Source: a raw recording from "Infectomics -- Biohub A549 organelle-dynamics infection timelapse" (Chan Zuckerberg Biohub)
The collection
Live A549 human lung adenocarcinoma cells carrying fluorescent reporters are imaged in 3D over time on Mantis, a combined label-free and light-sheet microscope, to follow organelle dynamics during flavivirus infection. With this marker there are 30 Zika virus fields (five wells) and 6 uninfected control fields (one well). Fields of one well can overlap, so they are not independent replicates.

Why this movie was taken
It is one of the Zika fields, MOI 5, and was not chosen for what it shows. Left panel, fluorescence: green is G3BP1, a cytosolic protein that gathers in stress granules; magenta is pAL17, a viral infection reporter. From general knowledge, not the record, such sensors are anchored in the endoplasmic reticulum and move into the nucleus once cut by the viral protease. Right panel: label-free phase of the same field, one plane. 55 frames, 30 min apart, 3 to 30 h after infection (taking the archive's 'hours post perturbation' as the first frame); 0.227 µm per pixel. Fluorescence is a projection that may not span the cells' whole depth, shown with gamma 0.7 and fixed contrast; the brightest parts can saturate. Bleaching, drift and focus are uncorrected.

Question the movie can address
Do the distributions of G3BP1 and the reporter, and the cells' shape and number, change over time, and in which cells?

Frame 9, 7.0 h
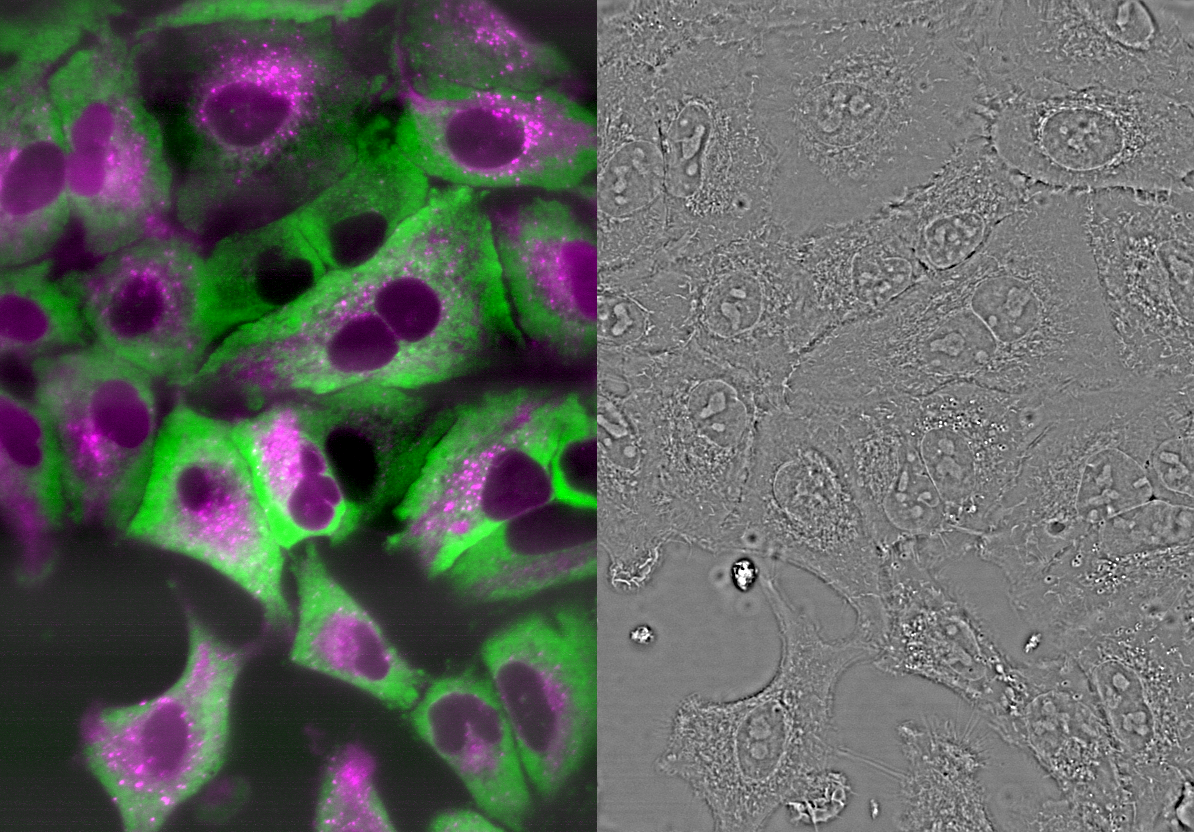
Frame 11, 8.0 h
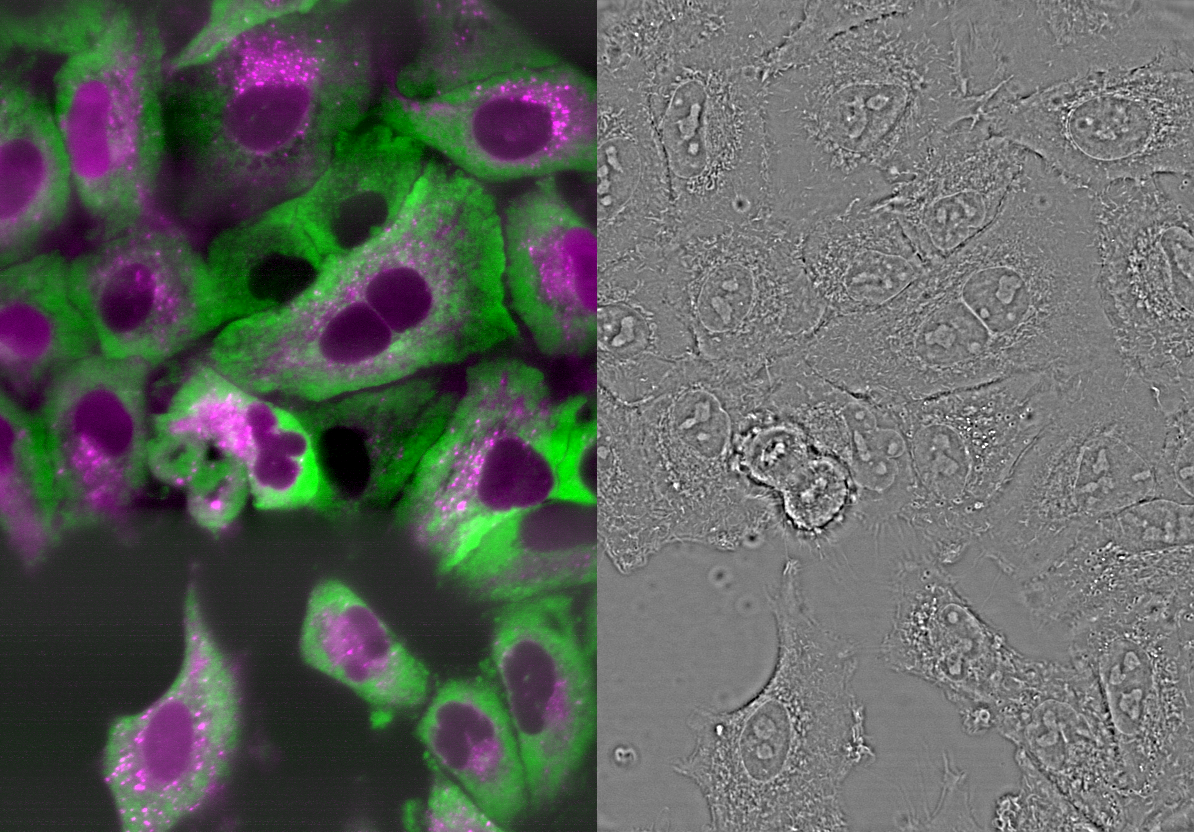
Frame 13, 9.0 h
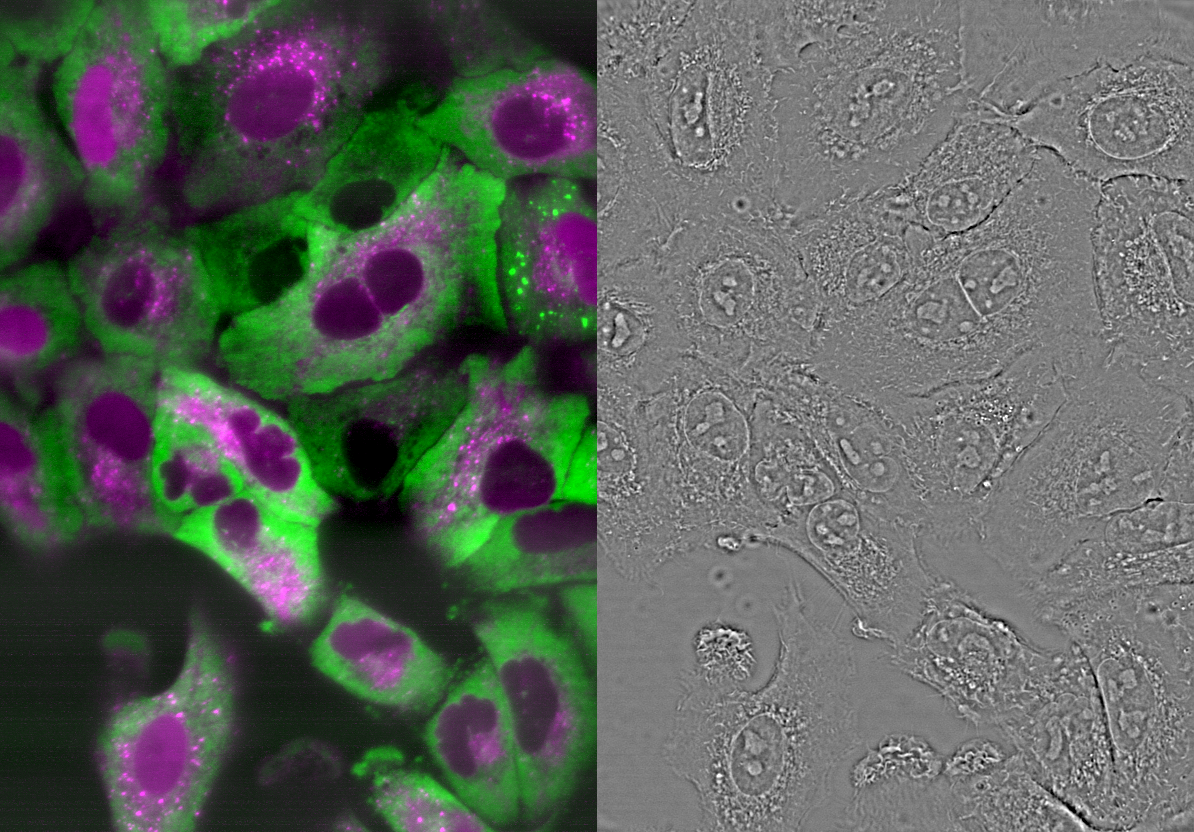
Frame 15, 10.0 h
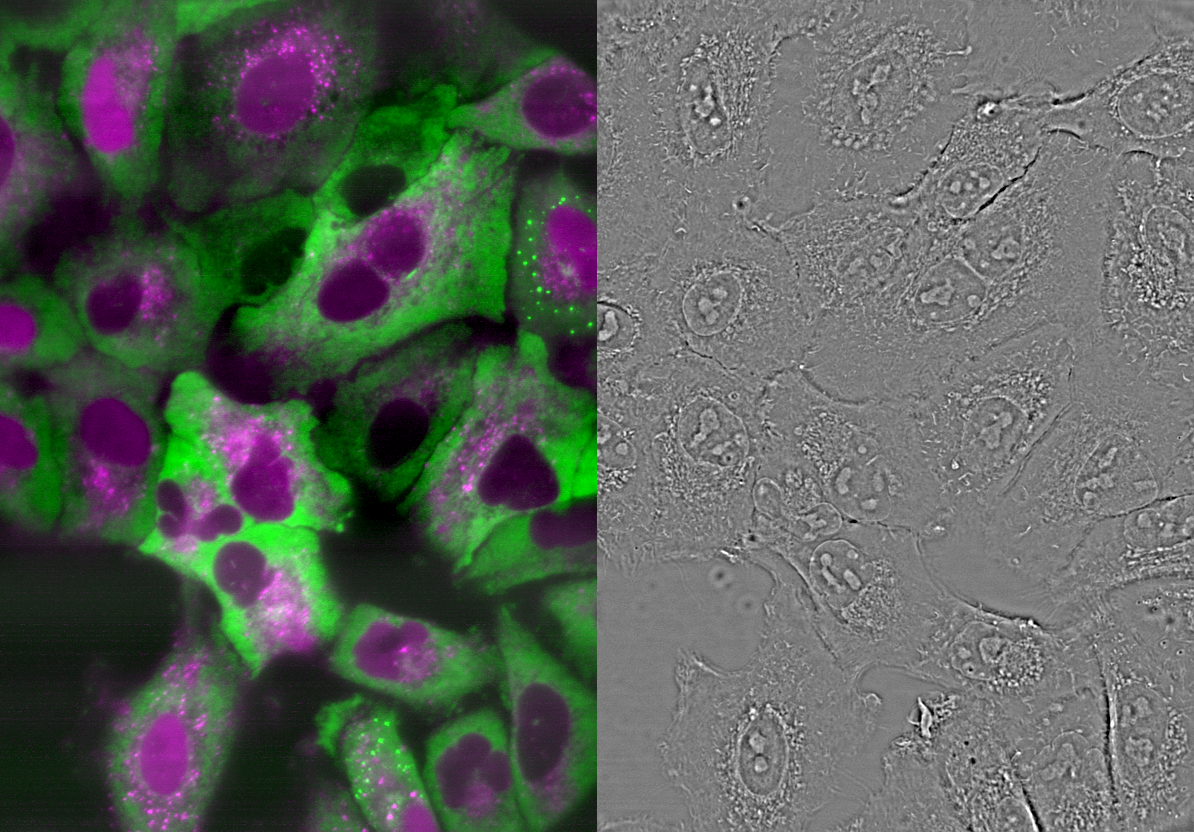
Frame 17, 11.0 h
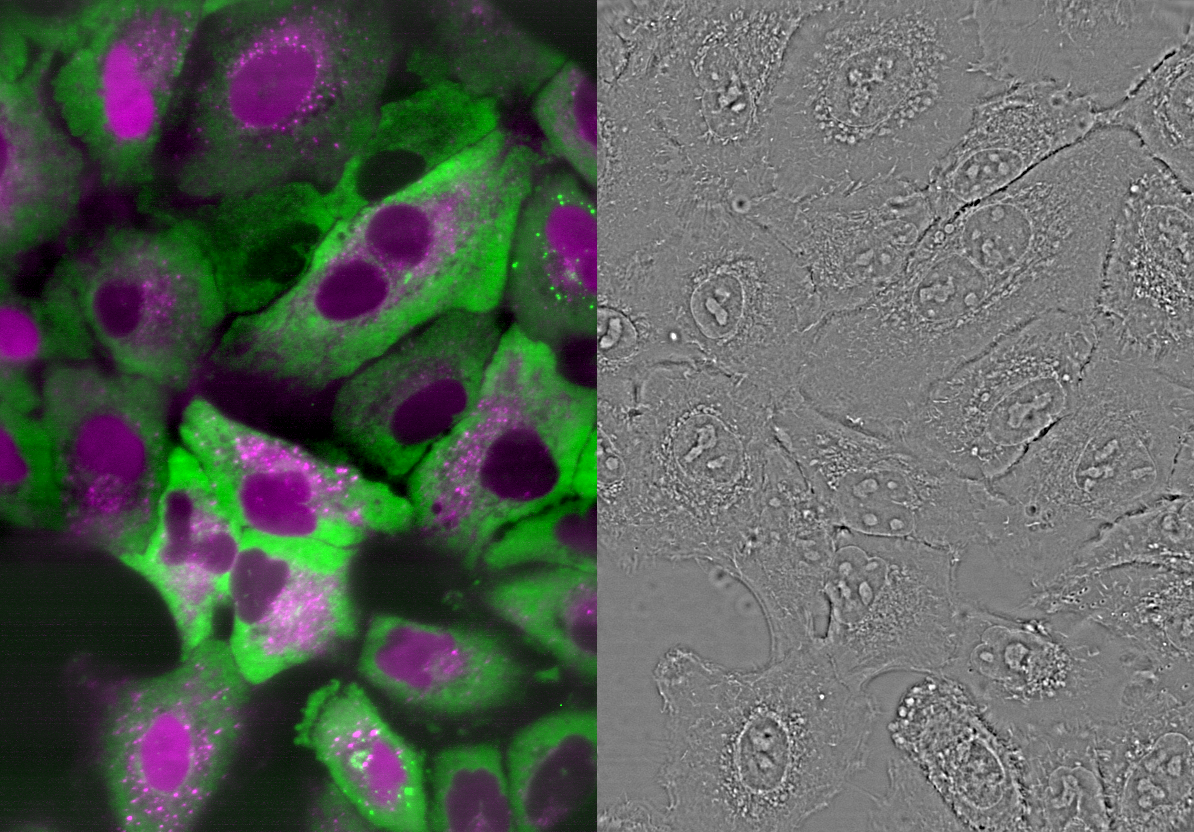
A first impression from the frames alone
A strongly reporter-positive cell loses its granules, vacuolates for about 11 h, then loses the vacuoles and stays spread. Frames: nuclear pAL17 brightens from about 6.5 h. Coarse G3BP1 foci at 12.0 h become fine by 12.5 h and are mostly gone by 13 h. Large G3BP1-free compartments open from 13 h and have closed by about 24.5 h, and the cell is still spread at 30 h with a bright nucleus. The binucleate cell and the partner collapsed after about 6-7 h of vacuoles. Established: Zika vacuolation is usually discussed as a route to paraptosis-like death. Inference: vacuolation may be reversible in some infected cells, perhaps when ER influx is relieved or granules dissolve early. Alternatively, these compartments may be a different organelle, such as macropinosomes.

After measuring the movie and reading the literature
Zika-infected cells can lose their giant vacuoles
In 5 of 13 hand-picked Zika-infected lung cells, large clear spaces in the cell appeared and then went away while the cell stayed spread, but 4 of those 5 collapsed within about five hours anyway, so losing the spaces is not shown to be a rescue.

What could not be tested comes first. The claim needs the 3D stack, to show that the spaces are closed inside the cell; an organelle marker; and an unselected count over all fields. None was available here. An automated area in the other cells was tried and supports reversal clearly in only one of four.

Zika is known for filling cells with large vacuoles, often described as a step in a paraptosis-like death. The reported cell does what the first reader saw. Its bent bright nucleus is tracked without a break from 12 to 30 h. Coarse G3BP1 granules appear in one frame, at 12.0 h, and are almost gone an hour later. Small spaces then open, fuse, reach about 107 µm² at 16 h, halve by 20 h and are zero from 24.5 h, with a brief rebound to 29 µm² at 23 h. Phase shows the same course. Part of the cell and some vacuoles lie beyond the top edge.

It is not a lone case. Of 13 vacuolated cells followed in five Zika fields, chosen by eye, 5 reversed: this one, three in D5 and one in C5. The clearest D5 cell is foam at 18.5 h and smooth at 20.5 h in both channels. The sampled frames of one uninfected field show nothing like it. Vacuolation is therefore not always one-way.

The hopeful reading fails on the counts. Four of the 5 reverters collapsed, about 1 to 5 h after their vacuoles had gone; 6 of 7 non-reverters collapsed. The main cell was watched for only 5 to 5.5 h after closure, so its survival may just mean that filming stopped. Early granule loss does not explain reversal: the binucleate neighbour also lost most granules and died, and two D5 cells show no obvious burst before vacuolating.

The compartment and the mechanism are untested. Dilated ER and macropinosome or endolysosome fusion both fit. At 20-21 h the main space had a thin outer wall, so outward rupture and respreading is possible. Projection or focus alone is unlikely, because fluorescence and phase lose the spaces together, but it is not excluded.

No paper comes with the record. The nearest paper opened, a review, lists virus-induced vacuolation mainly as irreversible, with an early transient wave for SV40. What is left as new is late reversal in single Zika-infected cells; I could not reach the main Zika vacuolation paper, so this is provisional.

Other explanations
1) Replacement by another cell: excluded in the main cell by the tracked nucleus, <0.03. 2) Gaps between cells, or holes in the flat lamella open to the outside: spaces begin as many small ones around a granular perinuclear zone in both channels, but at frames 35-37 the main space has a thin outer wall beside a retracting neighbour, so outward rupture and refilling by respreading is possible; 0.2 for the main cell, less for D5 C, whose foam vanished. 3) Projection or focus effect, with vacuoles leaving the imaged depth: both the projection and one phase plane lose them together and other cells stay in focus; 0.1. 4) If internal, dilated ER that drains (about 0.4), or macropinosomes/endolysosomes that fuse and recycle (about 0.3): no marker here separates them. 5) Early granule loss enables reversal: not supported. The binucleate cell also lost most granules and died; D5 B and C show no obvious burst in sampled frames; granule-like contrast stays high after closure in D5 A (30-49) and late in C5 (34-38), though this index also picks up edges; <0.1. 6) Imaging stress alone: nothing similar in one control field; low but weakly tested.

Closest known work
Nearest opened: PMC5342458 (passages), review. It separates transient vacuolation, tied to an inducer's presence, from irreversible vacuolation leading to death; lists virus-induced cases mainly as irreversible, with dengue and West Nile vacuoles presumably from ER; gives SV40 an early transient and a late irreversible wave. Same: transience is possible in virus-treated cells. Left as new: single Zika-infected cells reverting late, after reporter activation, then mostly collapsing. PMC9640912 (passages opened): live ER-anchored protease reporter, nuclear from about 8 h in dengue; the passages returned did not mention vacuoles. Abstracts or openings only: PMC11581322, BK polyomavirus, transient vacuoles from 3 h at large dose, an entry effect, whereas here vacuoles start at 13 h or later; PMC7508361 and PMC9555206, Zika with caspase-independent death in myoblasts, and vacuoles called a signature of paraptosis in neural progenitors; PMC6613768, Zika suppresses stress granules. The 2017 Zika paraptosis paper (Monel et al., from memory) was not returned by a title search, so I could not check its time-lapse for reversal.

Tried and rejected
Cell replacement. Granule loss as cause of reversal. Reversal as rescue: 4 of 5 reverters collapsed, against 6 of 7 non-reverters. Automated area for other cells: clear for the C5 cell, noisy for D5 A, not supportive for D5 B, failed for D5 C. B5 cell partly refilled but kept a G3BP1-poor ring, so not counted. B6: one followed cell collapsed by frame 46, the other was still vacuolated then.

